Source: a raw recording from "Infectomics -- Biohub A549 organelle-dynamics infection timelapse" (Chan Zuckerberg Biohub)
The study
The archive collects 3D timelapses of live A549 human lung adenocarcinoma cells carrying fluorescent reporters, filmed on Mantis, a combined label-free and light-sheet microscope, either uninfected or infected with a flavivirus. With this marker there are 45 Zika fields (MOI 5, five wells) and 9 uninfected fields (one well).

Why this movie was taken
It is one field of many, from Zika well B4, MOI 5, and was not chosen for what it shows. Left panel: fluorescence, green = SEC61B (endoplasmic reticulum), magenta = pAL17 (viral infection reporter). From general knowledge, not the record, such sensors are anchored in the ER and move into the nucleus once cut by the viral protease. Right panel: label-free phase of the same field, one plane. 57 frames, 30 min apart, 5 to 33 h after infection (taking the archive's 'hours post perturbation' as the first frame); 9 frames are empty and shown black. 0.260 µm per pixel. Fluorescence is a projection that may not span the cells' whole depth, shown with gamma 0.7 and fixed contrast; the brightest parts can saturate. Bleaching, drift and focus are uncorrected. Fields of one well may overlap.

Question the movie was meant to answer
Do the ER marker, the infection reporter and cell shape change over time after Zika virus is added, and if so when and in which cells?

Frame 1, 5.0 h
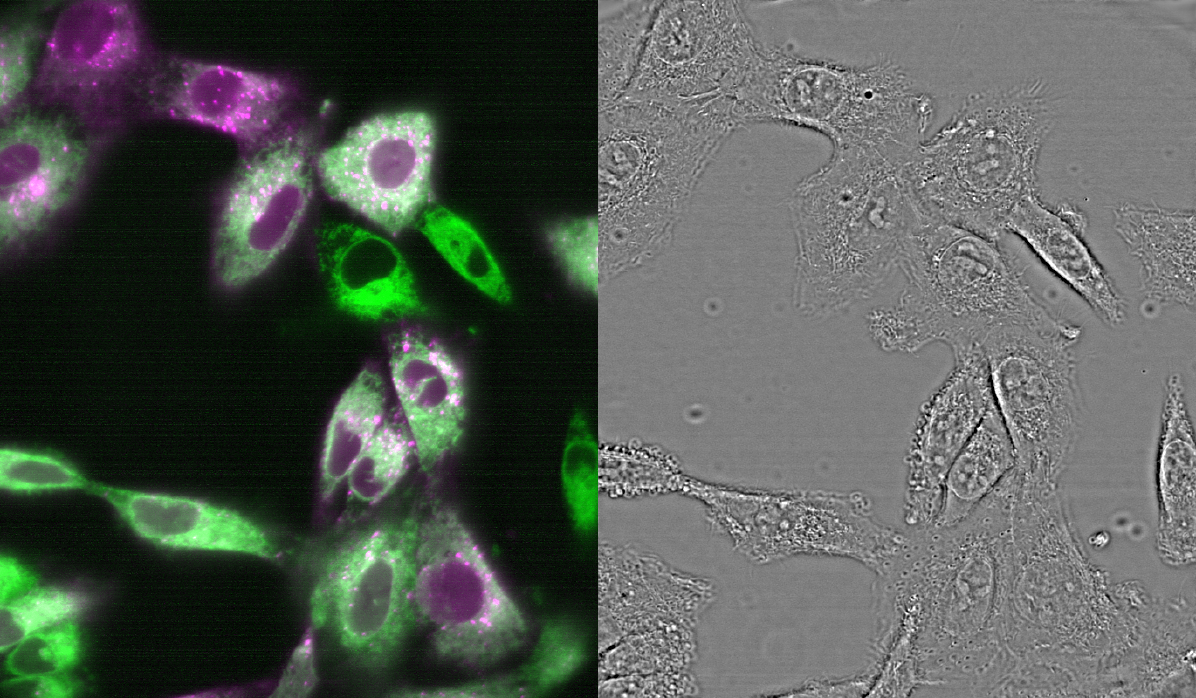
These are A549 lung epithelial cells, whose endoplasmic reticulum (ER) is marked by SEC61B, a subunit of the channel that feeds new proteins into the ER. Zika depends on this organelle: from other work, its genome is translated there into one polyprotein, cut partly by the viral NS2B-NS3 protease, and ER membrane is remodelled into replication compartments. pAL17 should sense that protease by moving from ER to nucleus, so the movie tests when each cell makes active protease and whether its ER and shape then change.

At 5 h the cells look healthy: most are flat and spread, with clear nuclei and nucleoli in phase. SEC61B forms a reticulum continuous with the nuclear envelope, which folds into the nucleus in two cells of the central cluster. One cell above that cluster has dense ER beside its nucleus, so such a mass need not mean infection.

Reporter level varies widely. Two SEC61B-bright cells show almost no pAL17 and may be unable to report infection. Many others already have diffuse nuclear pAL17, plus cytoplasmic puncta, possibly lysosomes or aggregates. Because protease is probably scarce this early, the nuclear signal may be baseline leakage, and SEC61B's absence from nuclei makes it stand out. Only a later rise within individual cells would argue for infection.

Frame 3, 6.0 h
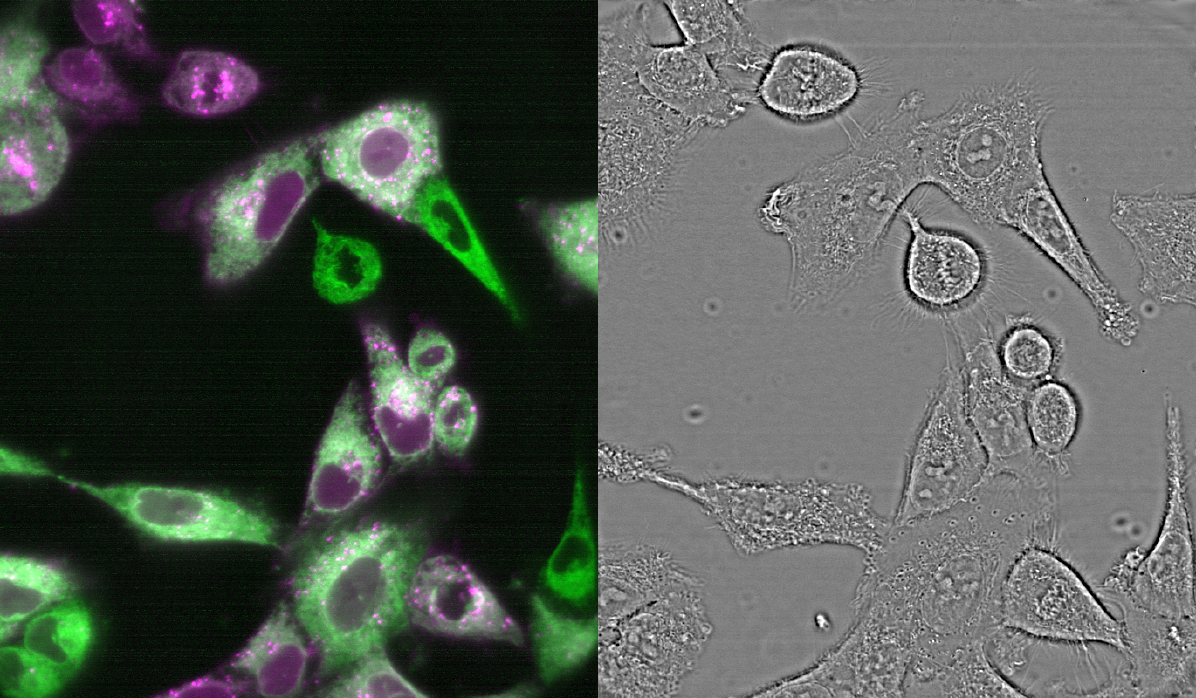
Several cells are dividing, so the Zika inoculum has not stopped the cell cycle in them. The upper right cell of the central trio rounds up at 5.5 h, its ER pushed to the periphery and into strands. By 6.0 h it has become two small daughters, each with an ER-bounded nucleus. A rounded cell at the upper left probably also divided. Three more are now in mitosis: the upper reporter-rich cell and the SEC61B-bright, pAL17-poor cell have rounded over retraction fibres, with condensed chromosomes visible in phase, while a lower cell is rounding.

That lower cell also loses its uniform nuclear pAL17. Envelope breakdown probably lets the soluble pool mix with the cytoplasm, leaving the chromosomes as a dark core. The new daughters already show nuclear pAL17 again, consistent with rapid re-import.

Mitosis therefore changes shape, ER layout and reporter location without implicating protease. Non-dividing neighbours show no clear nuclear rise, so infection remains unproven here.

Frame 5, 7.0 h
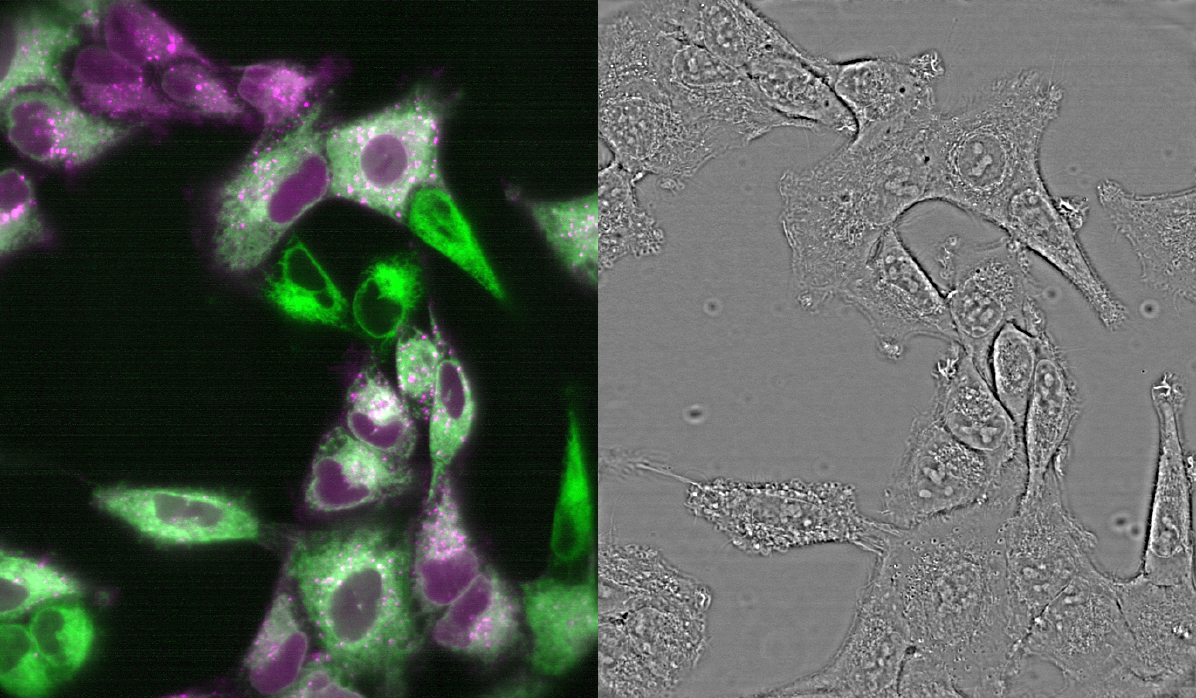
The cells caught in mitosis at 6.0 h complete division and their daughters respread, so Zika exposure has not blocked mitotic exit in them. By 6.5 h the lower cell, the SEC61B-bright, pAL17-poor cell and the upper reporter-rich cell have each become a pair; by 7.0 h most daughters have flattened or elongated against neighbours. In the pAL17-poor pair, ER already encloses each nucleus at 6.5 h and gathers to one side, then spreads into a fringed network, as membrane is probably redistributed from the mitotic periphery.

The lower pair regains strong nuclear pAL17 within 30 min. Such speed fits re-import of a pre-existing soluble pool better than fresh protease cleavage, supporting the earlier interpretation. The pAL17-poor daughters' nuclei stay dark, as expected without much reporter.

Neighbours that did not divide, including the large flat cell beside the lower pair, show no clear nuclear gain, so there is still no convincing sign of protease activity.

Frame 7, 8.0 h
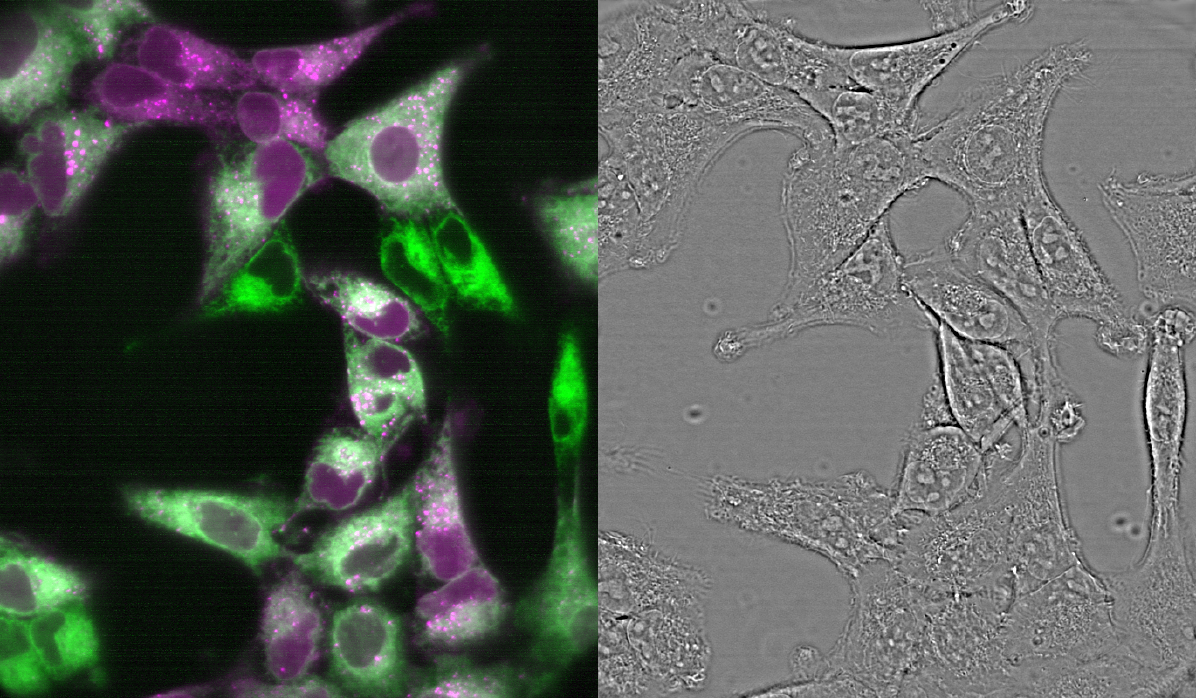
The large flat cell beside the lower pair, earlier used as a non-dividing control, now divides. At 7.5 h it has rounded over retraction fibres, its ER surrounding a core that excludes both SEC61B and pAL17, probably condensed chromosomes. By 8.0 h two daughters lie there with ER-bounded nuclei, already respreading. Their nuclear pAL17 is no stronger than the mother's was, so this division again moves the reporter without suggesting protease activity.

The cells are also very motile. The two small daughters born around 5.5–6 h come back together, packed so closely that their boundary is hard to see, and one pAL17-poor cell settles against its SEC61B-bright neighbour. Two central cells keep a dense ER mass pressed into a kidney-shaped nucleus as they move. This could be crowded ER and Golgi or early viral remodelling, but it is not clearly growing.

Nuclear pAL17 in other non-dividing cells shows no clear rise, so infection remains unproven.

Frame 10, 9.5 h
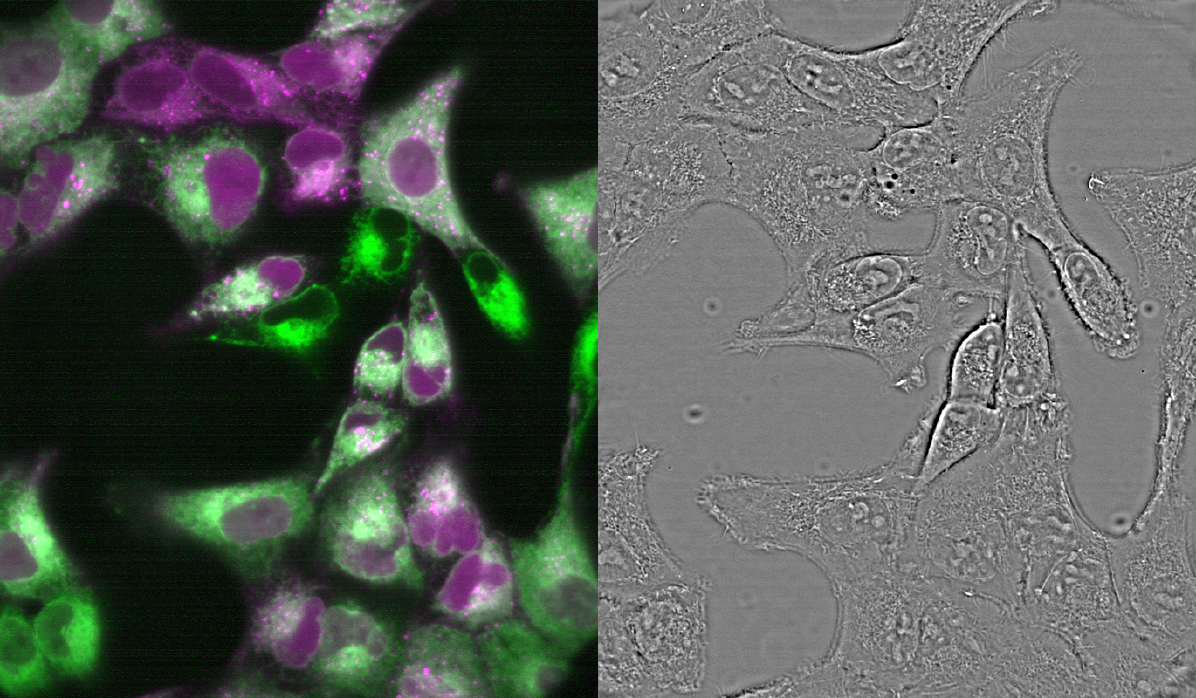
Nuclear pAL17 now begins to gain on the cytoplasm, the first sign that protease may be active, while most cells simply migrate and no new division is visible. Up to 7.0 h the median nucleus-to-cytoplasm ratio stayed near 0.9; it reaches 1.1 at 8.5 h and 1.3 at 9.5 h as nuclei brighten and cytoplasm dims. The clearest case is the cell below the upper reporter-rich row, which has not divided: its ratio goes from 1.1 at 8.0 h to 2.0 at 9.5 h. Mitosis and re-import cannot explain that, but the shift is small in many cells.

The three small cells of the central cluster shuffle past one another and elongate. One apparently slides up alongside the recently born pair, its nucleus at one end and dense ER at the other, though fast rearrangement leaves its identity uncertain. The pAL17-poor daughters separate by 8.5 h and remain apart at 9.5 h. Because the dense ER changes sides as these cells turn, it probably tracks cell polarity, as ER and Golgi packed near the centrosome would.

Among the lower cells, one reporter-rich daughter's nucleus becomes clearly lobed, and a daughter of the large flat cell gains dense ER over an indented nucleus. Crowding could explain both, as could early viral remodelling; lobed nuclei were already present at the left edge.

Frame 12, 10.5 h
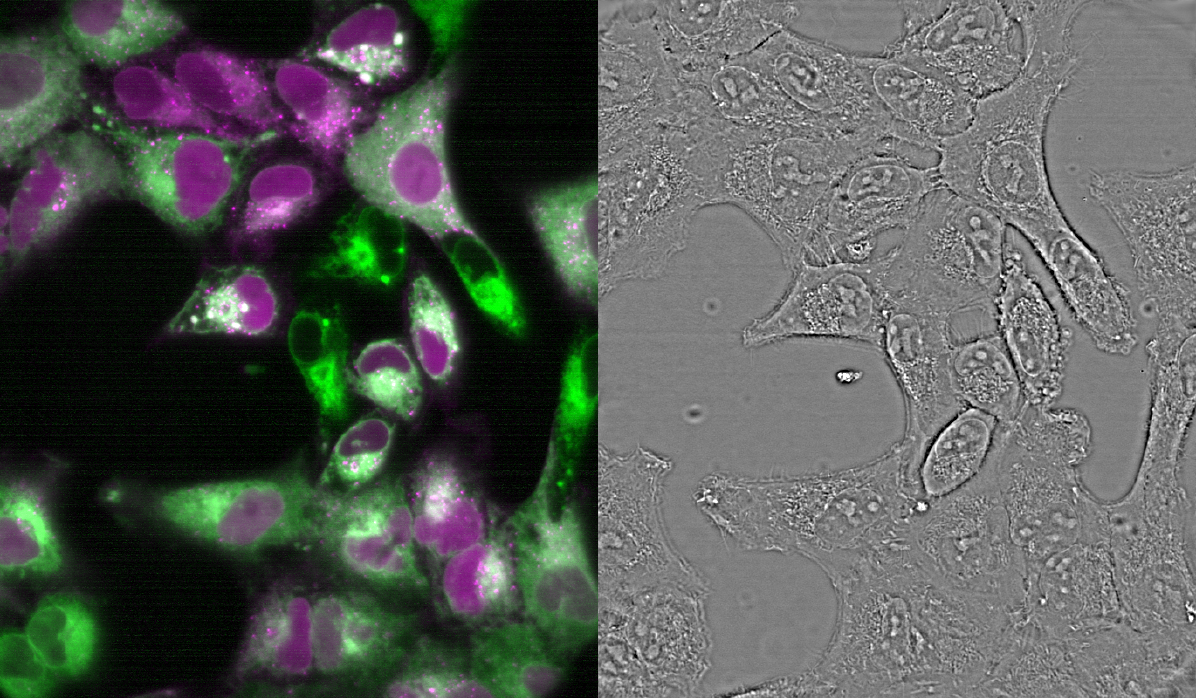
Compact ER-associated bodies now appear in several cells, as pAL17 visibly shifts into nuclei. The tapered reporter-rich cell carries a few small bright spots at 9.5–10.0 h; by 10.5 h it has several larger ones rich in SEC61B and pAL17, one against its nucleus. The cell at the top edge shows similar bodies. Two pAL17-poor cells gain sharp SEC61B foci beside the nuclear envelope at 10.5 h, so pAL17 aggregation alone cannot explain them all. Other work describes Zika clustering ER at many sites that later merge beside the nucleus (PMC10754076), but whorls from overexpressed ER proteins or ER-derived autophagic bodies would look alike.

The median nucleus-to-cytoplasm pAL17 ratio reaches 1.7, from 1.3 an hour earlier, and about half the reporter-bearing nuclei exceed 1.5. Cytoplasmic signal falls while nuclear signal holds, as expected if anchored reporter is being cut and imported; cell thickening would brighten both. Cells in the upper reporter-rich row lag, with ratios still near 1 in some, so onset is not synchronous.

Migration continues: the lower pAL17-poor cell leaves its tapered neighbour for the central cluster, swinging its dense ER around its nucleus. The elongated central cell's indented nucleus becomes a smooth oval, favouring reversible mechanical deformation there.

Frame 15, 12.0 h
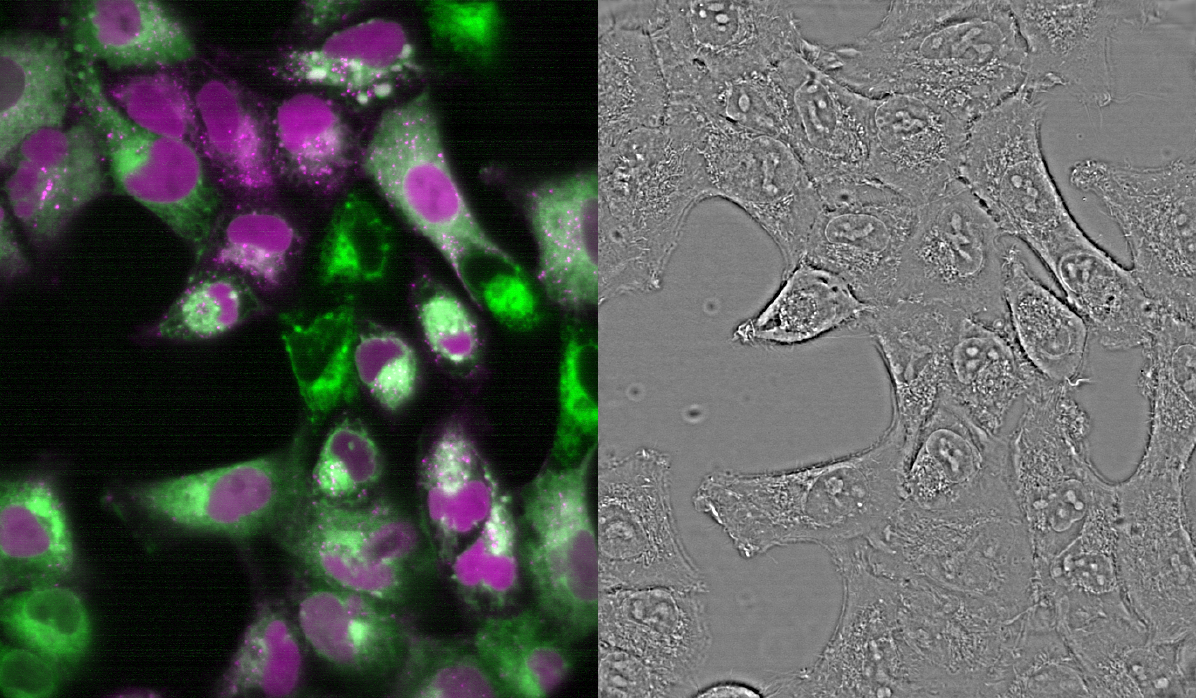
Protease activity now looks widespread: pAL17 leaves the cytoplasm as nuclei fill, in cells that have not divided. The median nucleus-to-cytoplasm ratio rises from 1.7 at 10.5 h to 2.4 at 12.0 h, and about 85% of reporter-bearing nuclei exceed 1.5. In the lower reporter-rich pair, nuclei become more lobed while the upper cell's ratio reaches 2.5, from 1.3 at 9.5 h. Narrowing and thickening would concentrate signal in both compartments, so they cannot account for the dimmer cytoplasm.

The compact ER bodies outlast the movement around them but do not grow in step. The top-edge cell keeps several bodies rich in SEC61B and pAL17, now strung beneath its nucleus as it flattens. In the tapered cell, the large separate bodies give way by 11.0 h to a dense ring-like ER mass; by 12.0 h the cell has contracted, with a deeply notched nucleus. Small SEC61B foci persist in the pAL17-poor cells.

The elongated central cell shortens, and its nucleus looks small beside a broad ER mass at 12.0 h. Fluctuating apparent nuclear size suggests tilting or compression, although ER expansion probably contributes.

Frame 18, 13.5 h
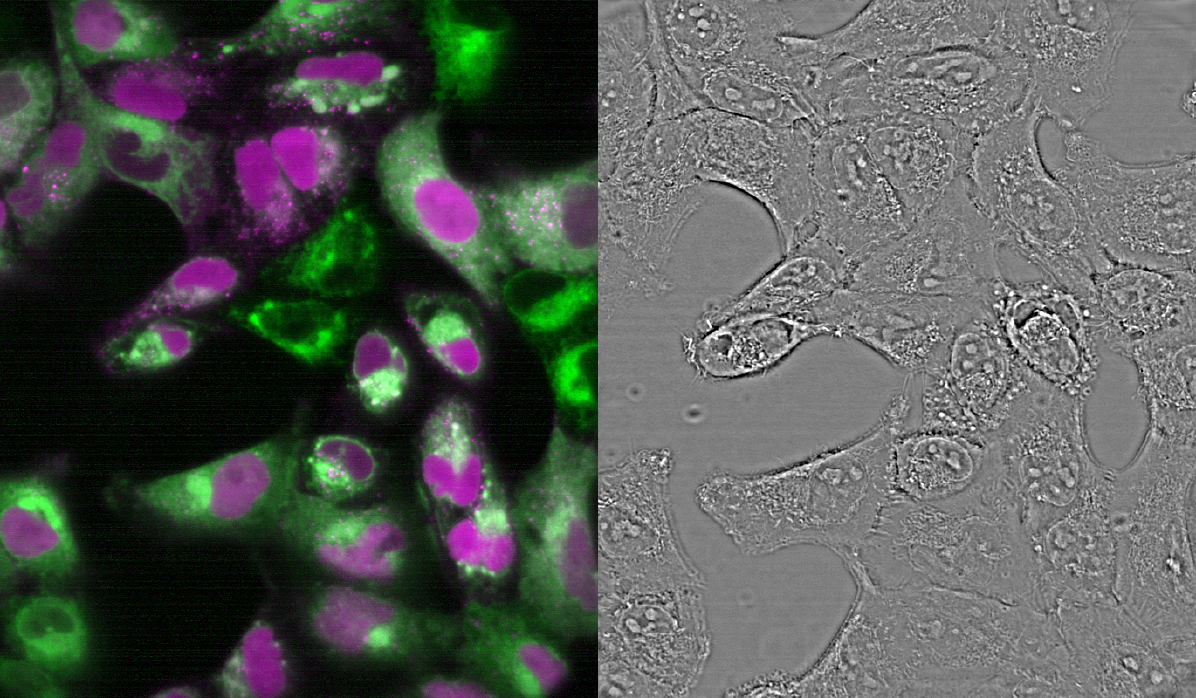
Two cells with dense ER now go through strong surface contraction, while pAL17 continues to move into nuclei across the field. The tapered cell pulls in and blebs at 12.5–13.0 h, then is smoother and elongated by 13.5 h. The elongated central cell blebs from 13.0 h and still does at 13.5 h. Both keep a single nucleus filled with pAL17 beside their ER mass, so this is not division, and nuclear fragmentation is not visible. Blebs form where actomyosin pressure lifts membrane off the cortex. Weakened adhesion or early virus-induced stress could cause it, but the tapered cell's partial recovery argues against completed death there.

The median nucleus-to-cytoplasm ratio is now about 3. The large upper-right cell follows: its nucleus brightens slightly while its cytoplasm dims, taking its ratio from 0.6 at 5.0 h to 1.7 at 12.0 h and 2.4 at 13.5 h without rounding, as progressive cleavage would do.

At the upper left, the cell with ER in its nuclear notch, whose ratio had reached 3.3, spreads a lacy network by 13.5 h and abruptly loses nuclear pAL17. Envelope breakdown at mitotic entry could explain this, as could transient leakage.

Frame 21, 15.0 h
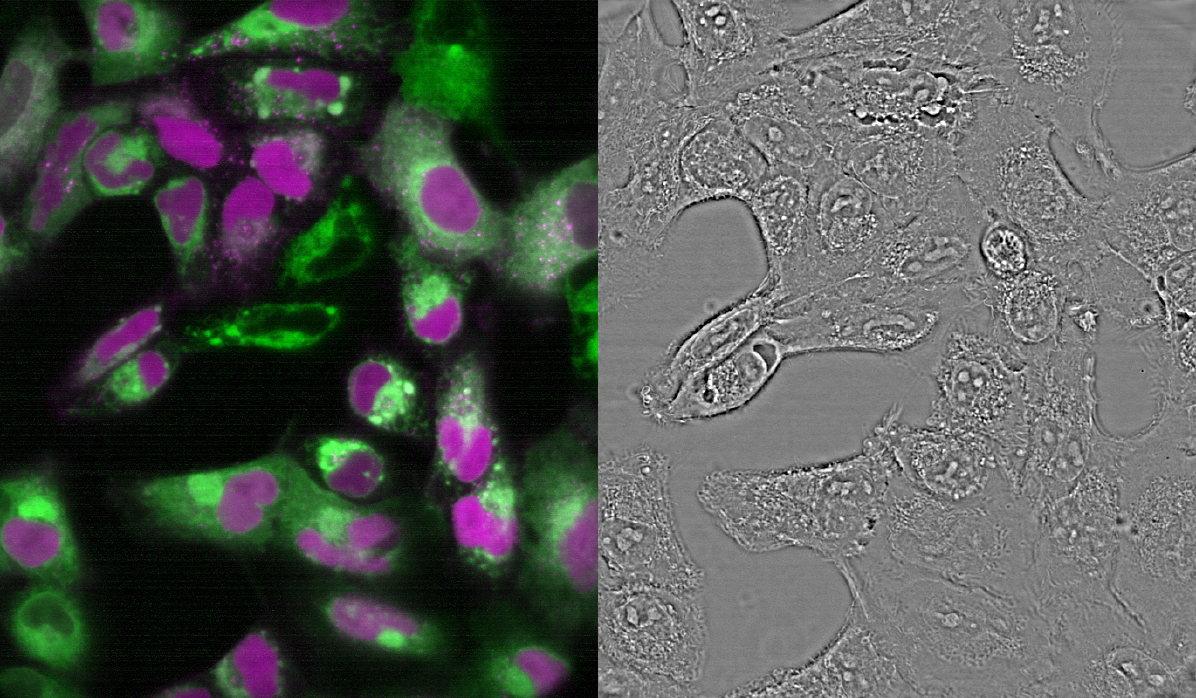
A cell with apparent protease activity completes mitosis: the upper-left cell, with more than threefold nuclear pAL17 at 13.0 h, rounds over retraction fibres at 14.0 h and is two daughters by 14.5 h. The loss of nuclear reporter by 13.5 h therefore probably reflected envelope breakdown at mitotic entry. Both daughters regain nuclear pAL17 by 15.0 h, fitting re-import, and one has ER pressed into a lobed nucleus. Zika replication at this stage evidently need not stop the cell cycle.

Across the field the median nucleus-to-cytoplasm ratio rises to about 4, mostly because the cytoplasm keeps dimming. The large upper-right cell reaches 2.9 at 14.5 h, then falls to 1.8 at 15.0 h as nuclear signal drops and cytoplasmic signal rises slightly. Spreading alone should not shift the ratio this way, so some soluble reporter may be escaping the nucleus.

Dense ER persists elsewhere. In the small cell above the lower flat cells, a perinuclear ring becomes a one-sided mass within 30 min, too fast for much new membrane and so probably redistribution. The top-edge cell's bodies stay compact while its surroundings turn strongly refractile, perhaps local stress or vacuolation. The central blebbing cell smooths, then contracts with its nucleus intact, while the pAL17-poor cell trails SEC61B foci along its tail.

